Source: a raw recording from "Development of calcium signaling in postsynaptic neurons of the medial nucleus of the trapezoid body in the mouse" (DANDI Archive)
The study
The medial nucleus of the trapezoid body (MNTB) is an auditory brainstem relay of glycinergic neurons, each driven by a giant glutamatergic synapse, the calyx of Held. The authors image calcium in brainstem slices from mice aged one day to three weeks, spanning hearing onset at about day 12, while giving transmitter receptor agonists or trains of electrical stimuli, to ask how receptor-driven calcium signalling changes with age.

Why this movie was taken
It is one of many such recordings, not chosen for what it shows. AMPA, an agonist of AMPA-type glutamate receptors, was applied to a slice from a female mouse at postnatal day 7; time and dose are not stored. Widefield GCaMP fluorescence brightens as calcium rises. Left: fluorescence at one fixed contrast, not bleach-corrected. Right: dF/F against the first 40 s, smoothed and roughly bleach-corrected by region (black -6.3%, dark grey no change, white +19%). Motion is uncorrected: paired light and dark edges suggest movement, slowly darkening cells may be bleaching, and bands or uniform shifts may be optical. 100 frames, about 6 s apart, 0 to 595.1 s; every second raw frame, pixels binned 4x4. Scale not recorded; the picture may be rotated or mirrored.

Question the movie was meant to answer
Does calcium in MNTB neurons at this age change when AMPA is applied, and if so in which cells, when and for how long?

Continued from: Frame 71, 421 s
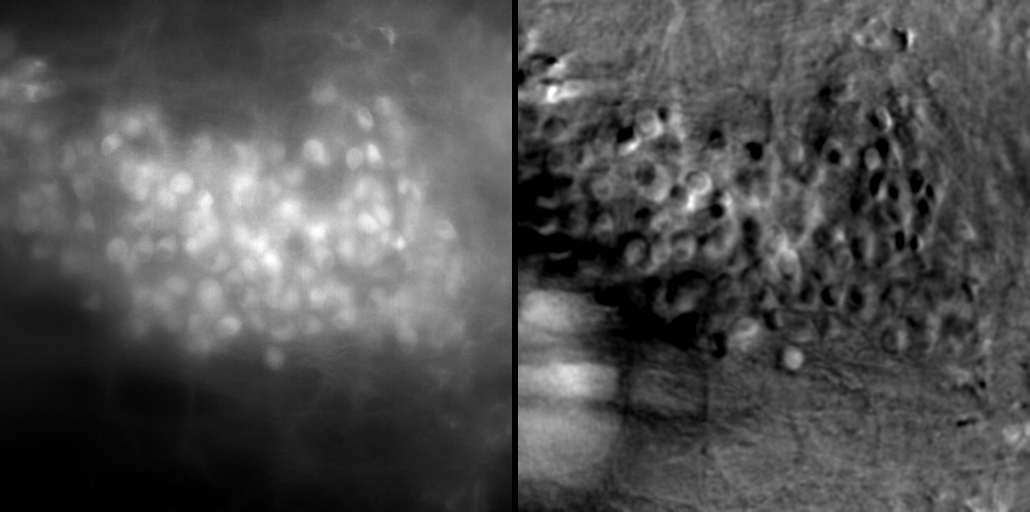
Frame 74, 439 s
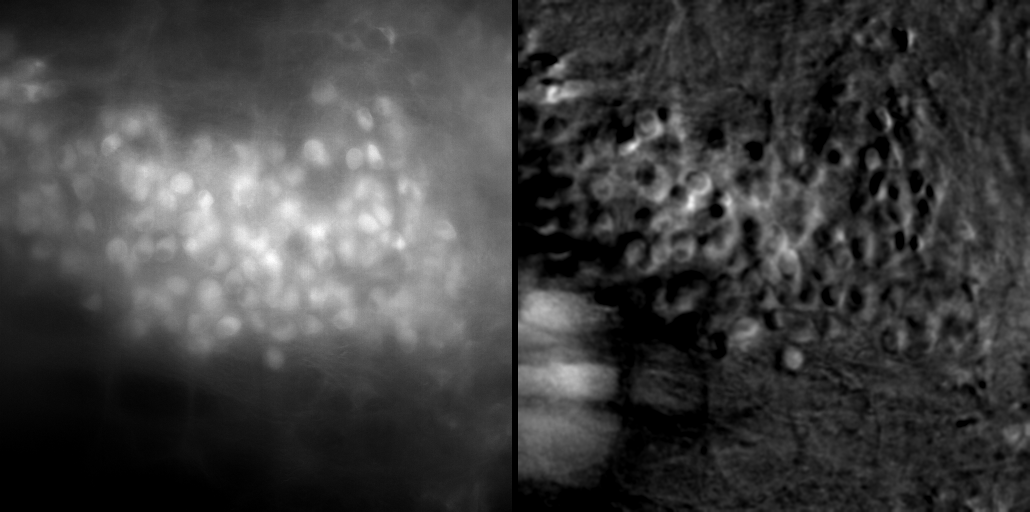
The responding MNTB neurons go on losing calcium through 439 s, and no new soma joins. The lone cell outside the margin has now lost about half of the rise it reached near 395 s, and the mid-nuclear soma with its adjoining strand about a third, though both remain above their surroundings. A decline over tens of seconds is slower than GCaMP would show after a brief burst of spikes, so some entry, probably under weakening AMPA drive, may still be holding calcium up; slow clearance of one large load could look the same.

Recruitment seems to have paused since about 403 s. Drug levels may have stopped rising, or the most sensitive and accessible cells may already have responded; far-end somata still show mainly unchanged movement edges.

At 439 s the tissue around the nucleus dims within one sample. That drop is shared by everything outside the nucleus and is probably optical, so it should not be read as calcium falling; the gradual loss in the two cells is separate from it.

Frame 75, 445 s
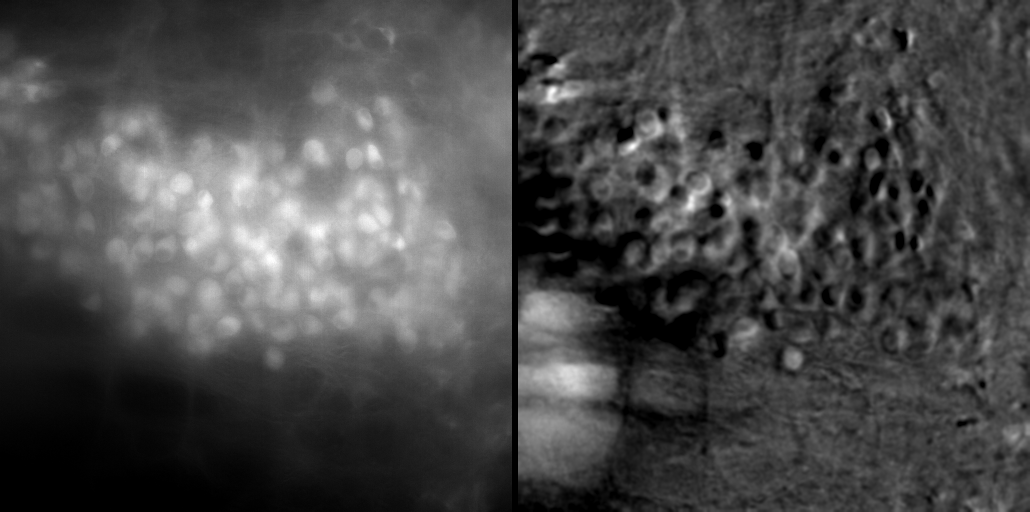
The MNTB neurons keep their remaining raised calcium with no visible change in this 6 s step, and no new soma joins. The mid-nuclear soma with its adjoining strand and the lone cell outside the margin are still above their surroundings, and their decline since about 395 s has slowed, as if calcium entry and clearance were coming closer to balance. Lasting but desensitized AMPA drive would fit, as would the slow tail of clearance. Far-end somata show mainly the same fixed movement edges.

The tissue around the nucleus regains part of the brightness it lost at 439 s, and the lone cell's contrast with it does not change. Such a quick reversal supports reading that dimming as optical: calcium clearing and re-entering across neurons and fibre tracts alike within two samples is unlikely.

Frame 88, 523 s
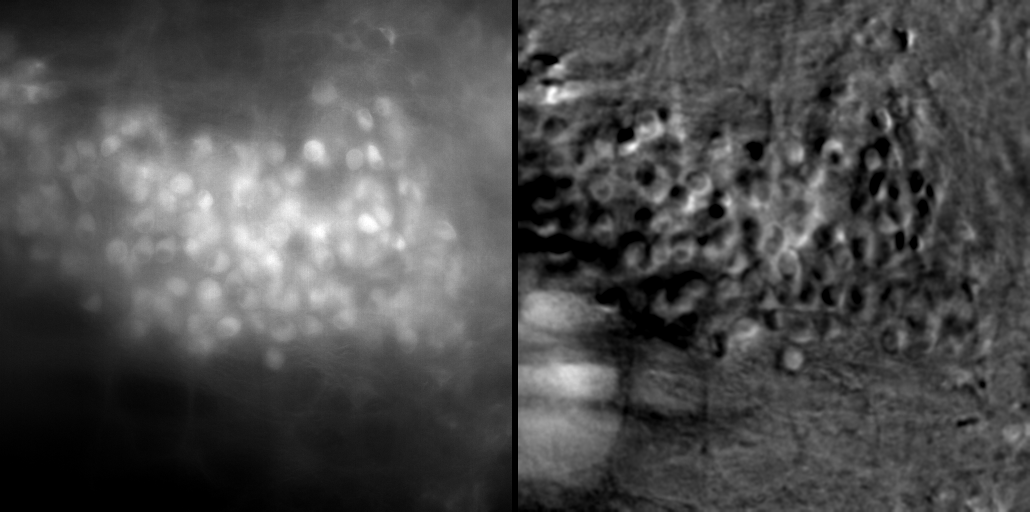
The calcium response resumes and now reaches the half of the MNTB that had been almost unresponsive, so the pause noted at 439 s was not the end of recruitment. It restarts at mid-nucleus, where somata brighten one after another at about 457 and 475 s, followed by others toward the first-responding end at about 487 and 505 s. Two well-separated somata toward the far end then brighten, one deeper at about 499 s and one near the margin by 511 s, in raw fluorescence as well as dF/F. The marginal cell gains a bright cap while its old dark spot remains, so calcium entry is likelier than renewed movement, although displacement still distorts its shape. A fainter neighbour lifts by 523 s, and the haze at mid-nucleus strengthens, probably in processes or out-of-focus cells.

Late, scattered onset fits continued AMPA drive meeting different thresholds or drug access; spontaneous activity is also possible. The deeper far-end soma is already fading at 523 s. The earlier mid-nuclear soma has lost more than half of its rise, and the lone cell about two thirds, so those responses are long transients rather than plateaus. Most far-end somata remain unrecruited.

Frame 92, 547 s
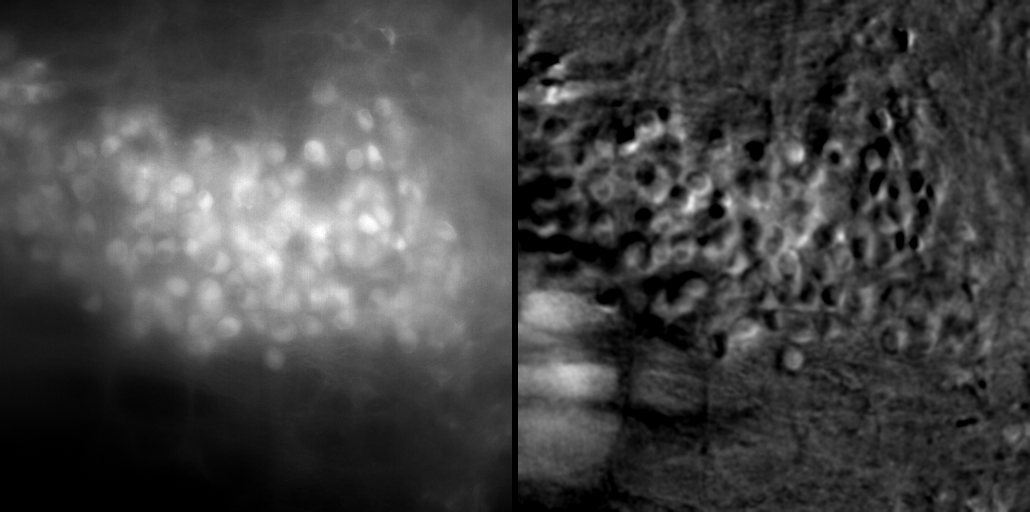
The MNTB neurons keep trading places in the calcium response: one late responder clears while others rise, so probable AMPA drive still produces staggered signals rather than a shared plateau. The far-end marginal soma, brightest at about 517 s, loses some 40% of its bright cap's rise by 547 s, while the old dark spot beside it stays put. Its fainter neighbour, just lifting at 523 s, is clearly brighter by about 535 s and holds. Two somata deeper in the far half also begin to brighten between 541 and 547 s; one lies beside strong movement edges and is less certain.

Because nearby cells rise and fall in opposite directions, neither one optical change nor drug washout explains both. Clearance, receptor desensitization and calcium-channel inactivation could each end one cell's signal early. The lone cell outside the margin keeps only about a third of its peak rise. The surrounding tissue dims from 535 s, but broadly and probably optically. Most far-end somata stay unrecruited.

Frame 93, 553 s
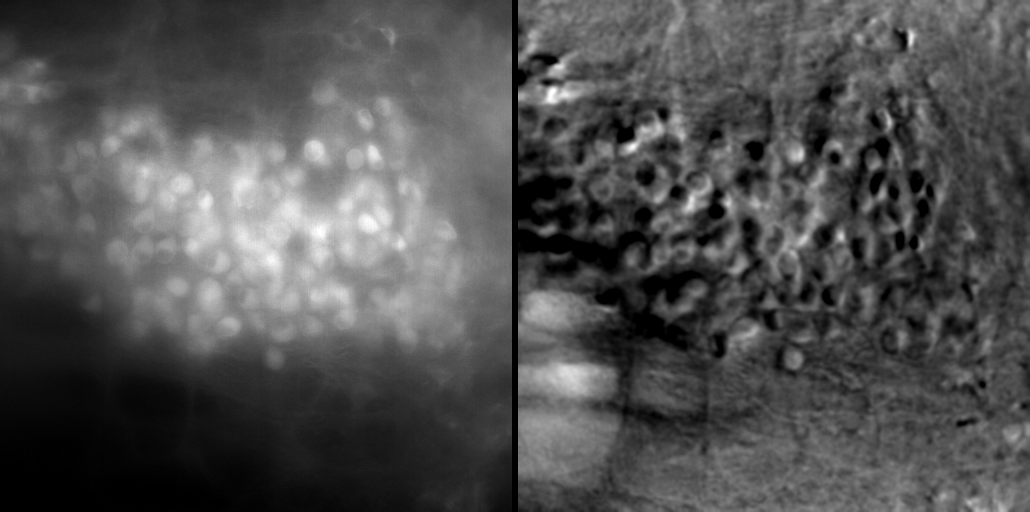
One more MNTB soma in the far half raises its calcium at 553 s, completing a rise that began at about 547 s, while the rest of the pattern changes little in this 6 s step. It brightens locally beside fixed dark movement edges, so calcium entry is likelier than another shift of the slice. The lone cell outside the margin still shows the residue of its rise, and the haze and strand at mid-nucleus are unchanged. Recruitment of single cells minutes after the first response fits AMPA drive that still brings a few neurons to threshold, though spontaneous activity could do the same.

The tissue on both sides of the nucleus lifts within one sample, undoing the dimming that began at 535 s, while the bright nucleus barely responds. This supports reading that dimming as optical rather than as AMPA washing out. Far-end somata mostly keep the same dark movement edges and show no response.

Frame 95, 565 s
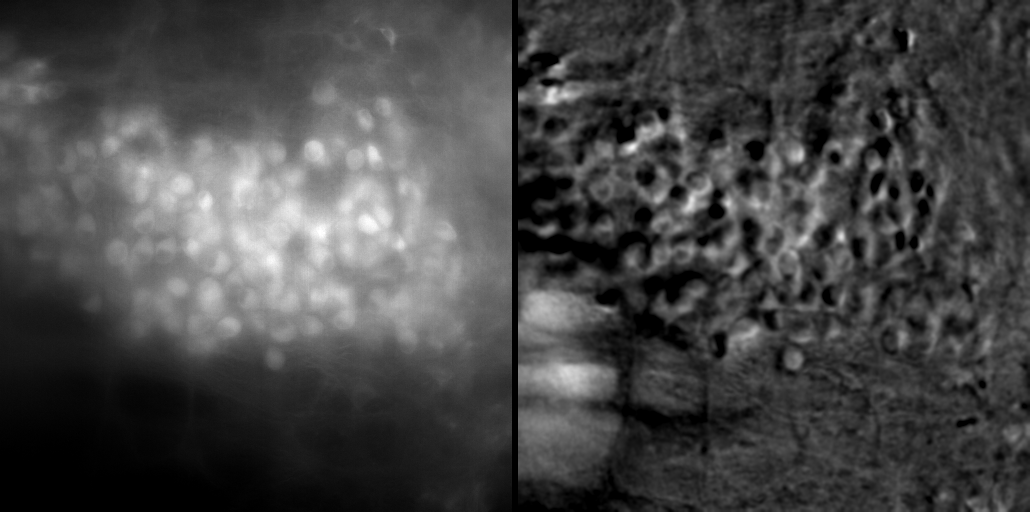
The MNTB neurons are still exchanging places at 565 s: a soma near the margin in the far half, close to the one that capped at 511 s, rises steadily from 553 s, while the far-half cells that brightened around 547 s are already fading. The lone cell outside the margin stays at the residue of its rise, and the mid-nuclear strand and haze persist. AMPA receptors are known from other work to desensitize within milliseconds of meeting AMPA, and those at this synapse before hearing lack most GluA2 and so pass calcium [PMC6961283]. If the drug is still present, each cell's rise would therefore probably rest on a small residual receptor current and the voltage-gated entry it sustains, and would end when those channels inactivate or clearance catches up.

The tissue around the nucleus dims in two steps, at 559 and 565 s, reversing the lift at 553 s. Fibre tracts and neighbouring cells darken together, so this is probably optical and not evidence of washout or recovery. Most far-end somata still show only fixed movement edges.

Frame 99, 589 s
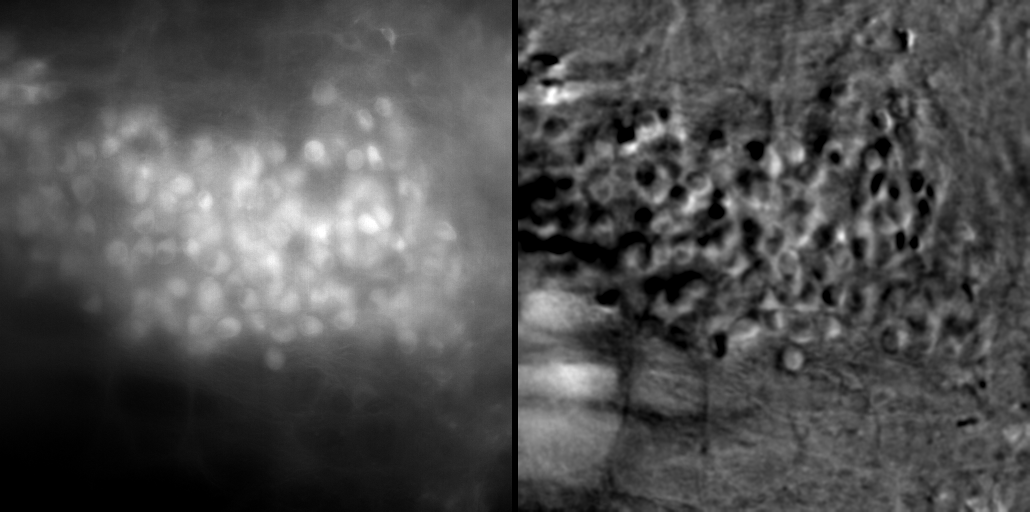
The MNTB neurons are still being recruited as the recording nears its end: two somata just inside the margin, close to the lone cell, raise their calcium one after the other. The first brightens along one side by 577 s and stays raised; the second, beside an old dark edge, gains a bright strip by 583 to 589 s. A triangular cell body or process next to it starts to brighten too. Near the opposite margin, a soma next to an already raised disc brightens by about 577 s and holds, and one soma in the far half does the same. The gains are local and staggered while nearby movement edges stay fixed, so calcium entry is likelier than another jolt, although partial filling leaves some doubt for the second cell.

Continued AMPA drive slowly bringing cells to threshold would fit, as would spontaneous activity. The lone cell keeps only about a quarter to a third of its peak rise and is no longer changing, so it has largely but not fully recovered. The surrounding tissue lifts again, broadly and probably optically, and most far-end somata remain unrecruited.

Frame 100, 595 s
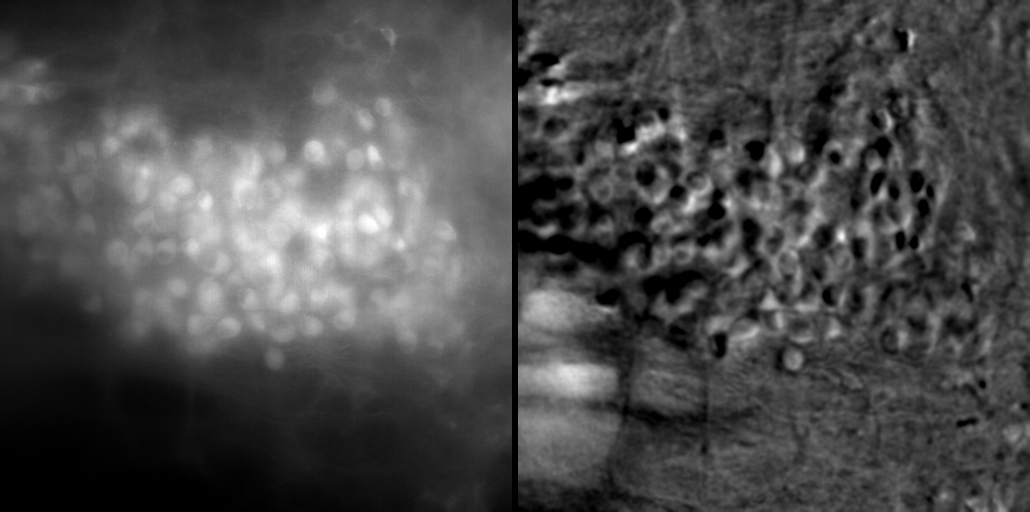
The MNTB neurons end the recording still being recruited: near the lone cell, the triangular cell body and a process beside it brighten further in this last 6 s step, and the soma with the bright strip keeps rising. Other recent responders have begun to decline. The lone cell outside the margin and the mid-nuclear strand are unchanged at their reduced level. The surrounding tissue dims slightly and broadly, again probably an optical change and not washout.

Over the whole recording, tissue around the nucleus raised calcium briefly from about 168 s, and at least forty soma-sized sites in and beside the nucleus followed from about 186 s onward, one by one. Most fell to half their height within about a minute; a few took longer, and the latest outlast the movie. Lasting AMPA drive against different thresholds, drug access and clearance is the simplest explanation, but without the application time and a drug-free control, spontaneous activity or poor cell health cannot be excluded for single cells. Fixed movement edges could also hide small rises, so the many apparently quiet somata are not proven insensitive to AMPA.

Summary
MNTB neurons receive glutamate from calyces of Held. AMPA would bypass the calyx and depolarize them directly, raising calcium through voltage-gated channels, calcium-permeable AMPA receptors (at this synapse before hearing they are GluA1-rich and nearly GluA2-free [PMC6961283]) or unblocked NMDA receptors, until pumps, exchangers and mitochondria clear it. GCaMP reports only the net result.

Nothing responded before about 162 s. Tissue around the nucleus then brightened, with cells and processes in it, by up to 9% beyond the far end at 186 to 192 s, and faded smoothly over the next two minutes. One MNTB soma filled by 192 s, two isolated ones at 210 to 216 s, then a cluster at the same end from 222 s. Recruitment spread to mid-nucleus by about 277 s, to a lone cell outside the margin by 379 to 385 s and, after a lull, into the far half at 499 to 595 s. Most rises fell to half within about a minute. The slice jolted for one sample at 120, 234 and 361 s, and straight bands of flicker at two edges were optical.

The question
The movie answers mostly. Calcium rises first and briefly in the tissue around the MNTB, then in a minority of MNTB neurons, at least forty soma-sized sites, one by one and without a nucleus-wide surge beyond a diffuse lift of about 2%. The best evidence is the surround at 174 to 198 s, the evenly filled soma at 192 to 204 s, the cluster at 252 s, the mid-nuclear soma at 277 s, and cells changing in opposite directions at 523 to 565 s. After correction for movement, a typical rise is about 5% above surroundings and lasts about 50 to 65 s at half height; the lone cell kept a quarter to a third of its rise to the end.

AMPA is the probable cause. In three other AMPA recordings of this dataset, and in an NMDA recording from this mouse, calcium also begins to rise between about 145 and 170 s, as a shared drug delay would produce. NMDA lifted most of the nucleus together, so sparse somatic recruitment here is not simply blindness of the imaging. Application time, dose and a drug-free control are still missing. Defocus and bleaching could hide small rises, so quiet cells are not proven insensitive.

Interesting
First, the surround responds before the nucleus and recovers while somata are still joining. It may hold glia or other neurons with more accessible or calcium-permeable receptors, or its AMPA receptors may desensitize sooner. I am fairly sure of the order, unsure of the cells. A glial marker, tetrodotoxin and an AMPA receptor blocker would test it.

Second, somatic recruitment is staggered over about 400 s and tends to move from one end toward the other, with exceptions. Neurons may differ in AMPA receptor number, excitability or drug access; if thresholds follow position, this could reflect the MNTB's frequency map. I am moderately sure of the order, unsure of its cause. Reversing bath flow and adding a co-perfused dye would help.

Third, responders clear within about a minute although new cells keep responding, so the drug is probably still acting when each cell's signal ends. Receptor desensitization, calcium-channel inactivation or clearance could set that time. The durations are fairly certain, the cause not. Blocking desensitization with cyclothiazide, or calcium channels, would separate these. Bright rims on some early responders are weaker evidence, because they mostly vanish once movement is corrected.

